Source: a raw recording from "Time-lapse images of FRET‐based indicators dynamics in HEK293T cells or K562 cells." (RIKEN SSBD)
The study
Clustered protocadherins are cell-surface adhesion proteins involved in neuronal self-recognition. The authors put a FRET donor or acceptor in the ectodomain, mix separately transfected cells and test for FRET between them. The collection compares original with optimized linkers, and matched with mismatched protocadherin pairs.

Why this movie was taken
It is one of several recordings of a non-identical pair with optimized linkers. Live human HEK293T cells express either a γB2γA3 chimera (mouse γB2 with EC2-EC3 from γA3) with mTurquoise2 in EC1, or γB2 with Venus in EC5; both lack the intracellular domain. Imaged 24 h after mixing, one confocal plane, 60x. Two panels show the same 27.6 x 7.2 µm field: top, cyan, donor (405 nm excitation); bottom, yellow, acceptor excited directly at 515 nm, not a FRET channel. 60 frames, about 1.04 s apart, 0 to 61.2 s. Between frames 10 (9.3 s) and 11 (10.5 s) a full-power 515 nm pulse was aimed at an undrawn 2.8 µm circle, about 37% from left and 45% from top (position inferred from the images). Lightly smoothed, enlarged 3x (0.046 µm per pixel); fixed contrast per channel, no drift or fading correction; brightest pixels saturate. Temperature unknown.

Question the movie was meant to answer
Does donor signal at the targeted spot change after the acceptor-bleaching pulse, compared with before and with elsewhere along the contact?

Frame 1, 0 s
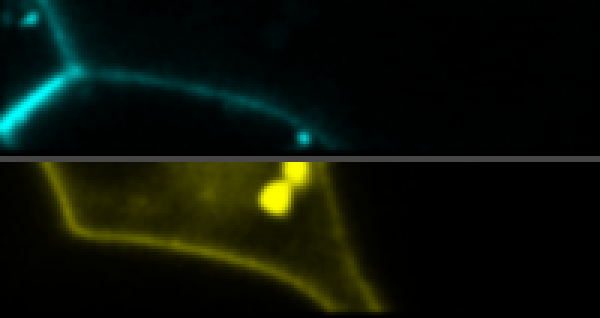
Human HEK293T cells are displaying two protocadherins that differ in the domains that choose a partner. In other structural work, clustered protocadherins on facing cells bind antiparallel through EC1 to EC4, with EC2 meeting EC3 and EC1 meeting EC4; a match in all these domains is needed for strong adhesion. That arrangement would bring EC1-mTurquoise2 near EC5-Venus across the cleft, close enough for the donor to pass energy to Venus. Here the chimera's γA3 EC2-EC3 should fit γB2 poorly, so the prediction is little pairing and little FRET. Bleaching Venus tests this: a donor that was being quenched should brighten at the spot.

Before the pulse, one Venus cell meets donor-bearing membrane along its left and lower edges, where both labels follow the same lines. Its right edge has no detectable donor, so it is probably free. The much brighter donor stretch beyond the three-way junction lacks Venus and is probably a contact between two donor cells, with two labelled membranes and perhaps matched chimeras gathering there. The lower contact's weaker donor therefore does not by itself show quenching. Overlap shows apposition, not binding. The intense Venus bodies inside the cell are probably secretory or endolysosomal stores.

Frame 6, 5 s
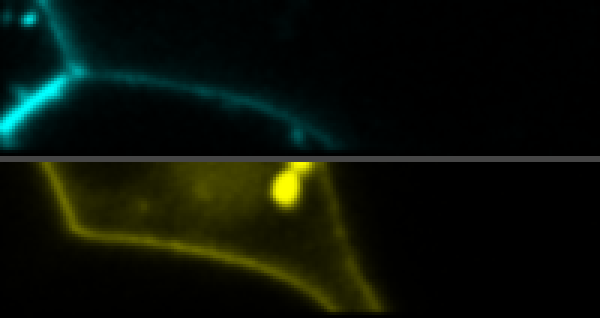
The surface protocadherins are nearly steady while compartments inside both cells move, so this is the resting baseline. Venus falls by about 3% in five seconds on shared and free edges alike, a slow loss to imaging. Donor at the middle of the shared lower contact varies by only 1 to 2%, while donor nearer its ends slips by several percent. Imaging alone is therefore not unmasking donor, and a sudden local rise after the pulse would stand out. A steady donor does not tell us whether any pairing exists.

In the Venus cell, the two bright bodies shift together by roughly half a micrometre, away from the lower contact, and the nearer one becomes more elongated. Their slow, joint movement suggests large, linked organelles pulled by the cytoskeleton or carried by cytoplasm, rather than a fast motor-driven run.

Just inside the donor cell, the punctum beside the contact dims and stretches, mostly within three seconds. It is probably a vesicle tilting or leaving the focal plane; fusion is possible, but the neighbouring membrane does not visibly brighten.

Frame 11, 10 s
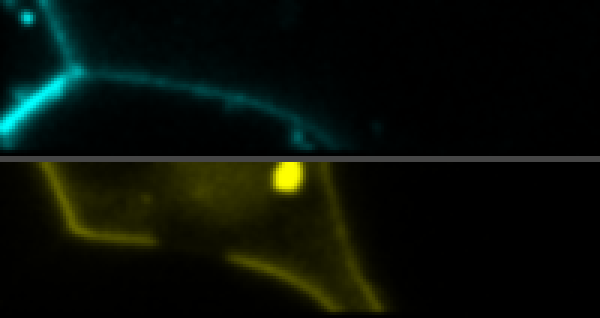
The pulse has destroyed about 85% of the Venus signal along roughly 3.6 µm of the lower contact, and the facing donor rises only slightly, by about 4%, in this first frame afterwards. If many EC1-mTurquoise2 tags had been passing energy to Venus, losing the acceptor should have released far more light: in sister recordings of matched pairs, the same test raised donor by 20 to 40%. The result therefore favours little FRET, as predicted for mismatched EC2-EC3 domains. The small rise exceeds the baseline scatter of about 1%, but need not be FRET, since illumination at YFP wavelengths can itself brighten some cyan proteins [PMC3072413]. The donor line stays continuous across the gap, so the contact is probably intact and γB2 still present but dark. The gap's sharp edges show that little unbleached γB2 has diffused in within about a second. Nearby intracellular Venus also dims, probably bleached by the same beam.

The Venus bodies keep travelling together, the lower by about 0.6 µm, as the upper leaves the field. The donor punctum beside the lower contact gains a small neighbour at 7 s and brightens only briefly, around 8 to 9 s, before dimming again. Its persistence argues that it has not fused completely with the membrane.

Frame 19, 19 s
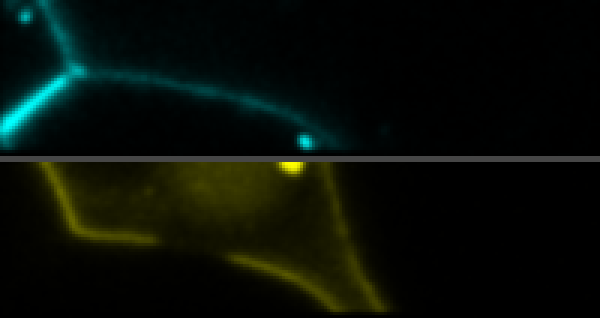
ΓB2-Venus hardly exchanges along the contact: nine seconds after the pulse, the dark stretch is still about 3.6 µm wide with its edges in place. A freely diffusing membrane protein would probably have blurred those edges noticeably by now, so γB2 here is slow or trapped. It lacks its intracellular domain, so direct anchoring through that tail cannot explain this; cis assemblies, crowding or residual trans binding could. Tail-less γB4, a close relative, builds ordered arrays between HEK293 cells [PMC11830823]. The facing donor stays about 4% above its starting level for most of this interval, then slips back toward it. No larger, delayed rise follows, which strengthens the case for little FRET but does not exclude weak adhesion.

Inside the Venus cell, the haze above the gap regains roughly a fifth of what the pulse removed within two to three seconds, then stops gaining. Some intracellular Venus is therefore probably mobile, perhaps refilling bleached ER. The large Venus body moves nearly 0.9 µm farther from the contact and partly leaves the field.

In the donor cell, the punctum by the contact brightens as its small neighbour disappears between 16 and 18 s. The two may have merged, or one elongated compartment may have become compact or turned.

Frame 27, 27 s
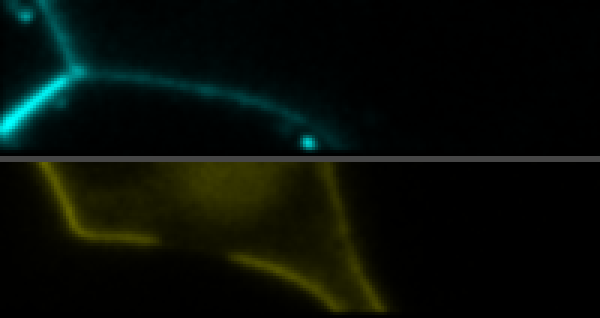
ΓB2-Venus remains trapped along the contact: about 17 s after the pulse, the gap is still roughly 3.6 µm wide and its edges have barely moved. A membrane protein diffusing at a modest 0.1 µm²/s would have spread nearly 2 µm by now, so most γB2 here must be much slower. The slight donor excess opposite the gap has gone: by 22 to 27 s that stretch is back within 1 to 2% of its level before the pulse, with no later rise. This continues to favour little FRET; immobility alone does not prove trans binding.

In the Venus cell, the haze above the gap is now a smooth, rounded patch. The ER refilling suggested earlier remains possible, but a grazing view of the nuclear envelope and nearby ER could also produce this shape. The large Venus body leaves the field by about 24 s, continuing away from the contact.

In the donor cell, a small, dim punctum appears beside the bright one at 26 s and is a faint smear nearer the membrane at 27 s. It is probably a mobile vesicle crossing the focal plane; fusion is not shown.

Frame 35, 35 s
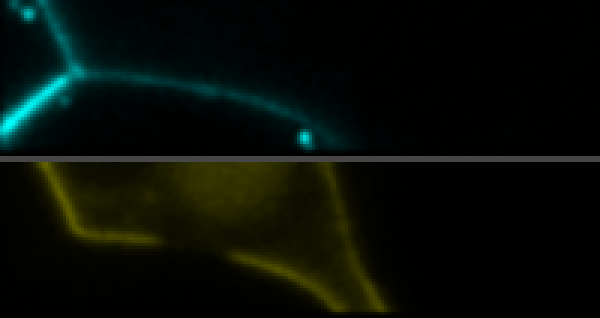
ΓB2-Venus along the contact is still not being replaced: some 25 s after the pulse, the dark stretch remains about 3.6 µm wide, with no infill. Simple diffusion at even 0.01 µm²/s would have smeared each edge by about 0.7 µm, but the edges have not measurably broadened, so most of this γB2 is slower still. No new Venus patch appears inside the gap, so there is also no sign that secretion is resupplying it. The facing donor remains continuous and is now about 5% below its starting level, much like donor elsewhere in the contacts, as expected from slow loss to imaging rather than from released FRET.

In the donor cell, the punctum beside the contact flattens and dims at the field's lower edge at 28 s, is back by 29 to 30 s, then hovers within a few tenths of a micrometre. Cropping during a brief excursion probably explains this dip. It does not explain the longer dimming in the first seconds, when the punctum lay closer to the contact and farther from the field's edge. Its restricted wandering suggests a compartment loosely tethered or caged near the cortex.

The Venus cell's rounded haze stays in place, fitting a large, stable structure such as perinuclear ER.

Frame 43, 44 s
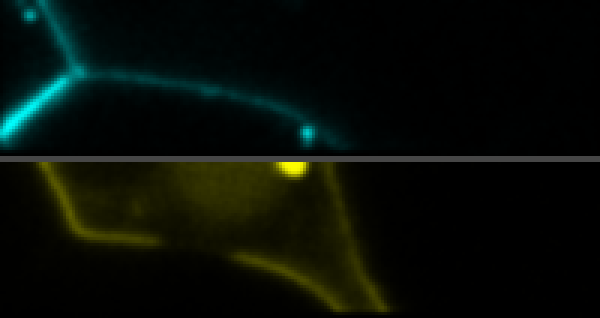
A Venus-filled compartment comes back into view, showing that intracellular stores in this cell keep moving while its surface γB2 does not. It first shows at the border of the field at 38 s, between the rounded haze and the free edge, moves in mainly from 39 to 43 s, then slows. At roughly 0.1 to 0.2 µm/s it is slow for a single motor-driven run; opposing motors or cytoplasmic flow could move such a large body. It may be the body that left by 24 s, now reversing, but another store cannot be excluded.

About 34 s after the pulse, the dark stretch of contact is still about 3.6 µm wide, and the compartment's return brings no visible supply to it. The facing donor is about as dim as at 35 s, with no late rise, again favouring little FRET.

In the donor cells, the punctum by the lower contact shifts only about 0.2 µm, as if still confined. A faint one beside the bright contact fades after about 39 s, probably leaving the focal plane.

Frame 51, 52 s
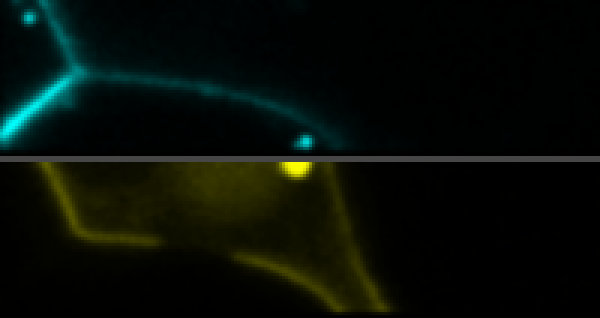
ΓB2-Venus along the contact remains essentially unexchanged about 42 s after the pulse: the dark stretch is still roughly 3.7 µm wide, with its ends in place. The unbleached Venus on either side has faded slowly under imaging, as has the free edge, so the contact's dimming is not evidence of γB2 moving into the gap. The facing donor line is continuous and shows no sustained rise, so the case for little FRET stands, while weak binding without close tags remains possible.

The large Venus compartment has nearly stopped, shifting less than 0.2 µm in eight seconds. Its earlier inward travel was therefore a bout of movement followed by a pause, as expected if motor forces balance or the organelle becomes tethered.

In the donor cell, the punctum by the lower contact drifts about 0.4 µm away from it, and from 48 to 49 s extends a small tail pointing away from the membrane. It could be a stretching tubule or an unresolved second vesicle; no separation is seen. A faint donor patch also appears beside the bright contact near the three-way junction by 50 to 52 s, probably a vesicle or membrane fold entering focus. Endocytosis there is possible but not shown.

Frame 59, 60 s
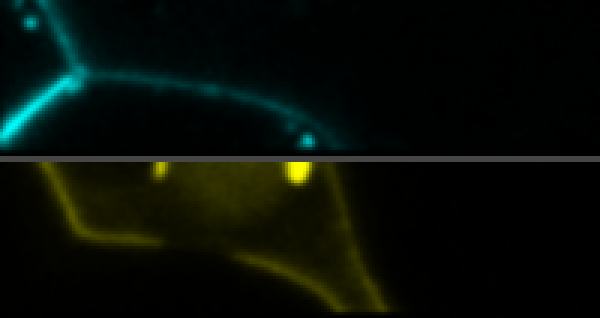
ΓB2-Venus on the surface stays trapped to the end: about 50 s after the pulse, the gap is still 3.7 to 3.8 µm wide. Its edges have broadened so little that diffusion is at most about 0.001 µm²/s. The facing donor shows no sustained rise; it has dimmed by 7 to 8%, like donor elsewhere in the contacts. The answer therefore stays little FRET, as expected for mismatched EC2-EC3 domains. Weak or differently oriented binding is not excluded.

Inside the Venus cell, the large compartment's leading edge advances toward the contact until 54 to 55 s, withdraws about 1 µm by 57 to 58 s, then returns. Such rapid reversals suggest opposing motors, or a large body rocking or changing shape. A second, smaller Venus compartment brightens on the far side of the haze from 55 to 58 s, probably entering focus, while moving away from the contact at about 0.25 µm/s, so it is not visibly resupplying the gap.

In the donor cells, the patch beside the bright contact nearly doubles in brightness around 54 s, then slides toward the three-way junction. A membrane fold or a vesicle held against the membrane fits this better than a departing endosome. The lower punctum keeps a small lobe pointing away from the contact until about 58 s, with no separation seen. A faint smear against the lower contact at 59 s becomes a spot between contact and punctum at 60 s; an endocytic vesicle is possible but unproven.

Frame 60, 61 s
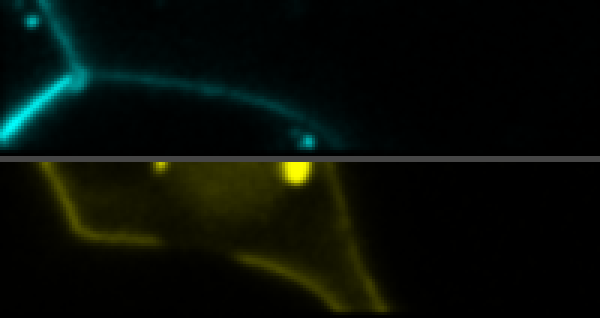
ΓB2-Venus on the surface ends the recording still trapped: about 51 s after the pulse, the dark stretch, over 3.5 µm long, has not refilled, and the donor facing it is no brighter than before. One more second adds no evidence that mTurquoise2 was being quenched, so the conclusion of little FRET stands.

The donor-cell compartments are still shifting. The faint spot between the lower punctum and the contact is present again, now about 0.2 µm closer to the punctum. That makes a bud just leaving the punctum less likely and slightly favours a vesicle coming from the contact side or tethered to the punctum, though one step this small could be jitter. The patch near the three-way junction can no longer be separated from the junction itself, as expected for a docked vesicle or folded membrane; fusion is not shown.

In the Venus cell, the smaller compartment withdraws another 0.2 µm or so from the contact and is partly out of the field, while the large one barely moves.

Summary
Two HEK293T cell populations present protocadherins across a shared contact: γB2-Venus on one side, the γB2γA3 chimera with EC1-mTurquoise2 on the other. In other structural work, matched EC1-EC4 domains pair antiparallel [PMC5106212]; here EC2-EC3 should fit poorly, predicting little pairing and little energy transfer. From 0 to 9 s both labels are nearly steady along the contact, apart from slow loss to imaging. The pulse, between 9.3 and 10.5 s, destroys about 85% of the Venus signal along 3.6 µm, yet the facing donor rises by only about 4% and is back to its starting level by 22 to 27 s. The dark stretch keeps its width and edges until 61 s, so surface γB2 is barely exchanging or being replaced. Intracellular Venus is more mobile: the haze above the gap regains roughly a fifth of its loss within two to three seconds. Stores keep moving: large Venus compartments leave by 24 s, one enters from 38 s and reverses between 55 and 58 s, and a smaller one appears around 55 s. In the donor cell, a punctum hovers near the contact throughout. None of these compartments visibly resupplies the gap.

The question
Donor at the target changes very little. It steps up by about 4% in the first frame after the pulse, against a baseline scatter of about 1%, while donor elsewhere in the contacts falls by 1 to 2%. The excess fades within about 15 s, and later drifts at the same place are equally large. In sister recordings, the same test raised donor at once by 28 and 38% at two γB2-γB2 contacts and by 21% at a matched chimera contact, and the rise lasted; two other recordings of this mismatched pair gave about 0 and 4%, the latter on contacts with moving bright puncta. The movie therefore answers clearly that FRET is far below that of matched pairs. It cannot say whether the remaining 4% is weak or chance FRET, drift, or a light effect: illumination at YFP wavelengths raises CFP and Cerulean by 10 to 15% [PMC3072413], though mTurquoise2 was not tested there. Little FRET also does not exclude weak or differently oriented binding. A donor-only contact given the same pulse, and more repeats, would settle this.

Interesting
First, γB2-Venus is nearly immobile at a supposedly mismatched contact, although it lacks its intracellular domain; edge broadening allows diffusion of at most about 0.001 µm²/s. Bleached Venus fails just as completely to recover at matched contacts in the sister recordings, so immobility does not report matching. Cis assemblies, crowding or residual trans binding could hold it; tail-less γB4 forms ordered arrays between HEK293 cells [PMC11830823], and γB2 ectodomains can also associate in cis [PMC5106212]. The immobility is fairly certain, the cause unknown. Bleaching the free edge, or cis-interface mutants, would help separate these.

Second, the donor-donor contact is far brighter than either donor-Venus contact from start to finish. Its donor signal is at least 1.7 times the sum of the two donor-Venus edges that meet it, an underestimate because it saturates, so two labelled membranes alone do not explain it. Matched chimeras probably accumulate there, although uneven distribution over each cell remains possible; I am moderately confident. Mixing chimera cells carrying donor with chimera cells carrying acceptor, then normalizing to a membrane marker, would test it.

Third, the large Venus compartments stay bright while moving and reversing. Because Venus dims in acid, they are probably not strongly acidic, perhaps secretory or early endosomal, though very high content could compensate. In γA3, the signal for endolysosomal delivery lies in the cytoplasmic tail [PMC4660814], and γB2 here lacks its tail, which also makes lysosomal delivery less expected. Confidence is low. Organelle markers, raising vesicle pH and depolymerizing microtubules would identify them and what moves them.

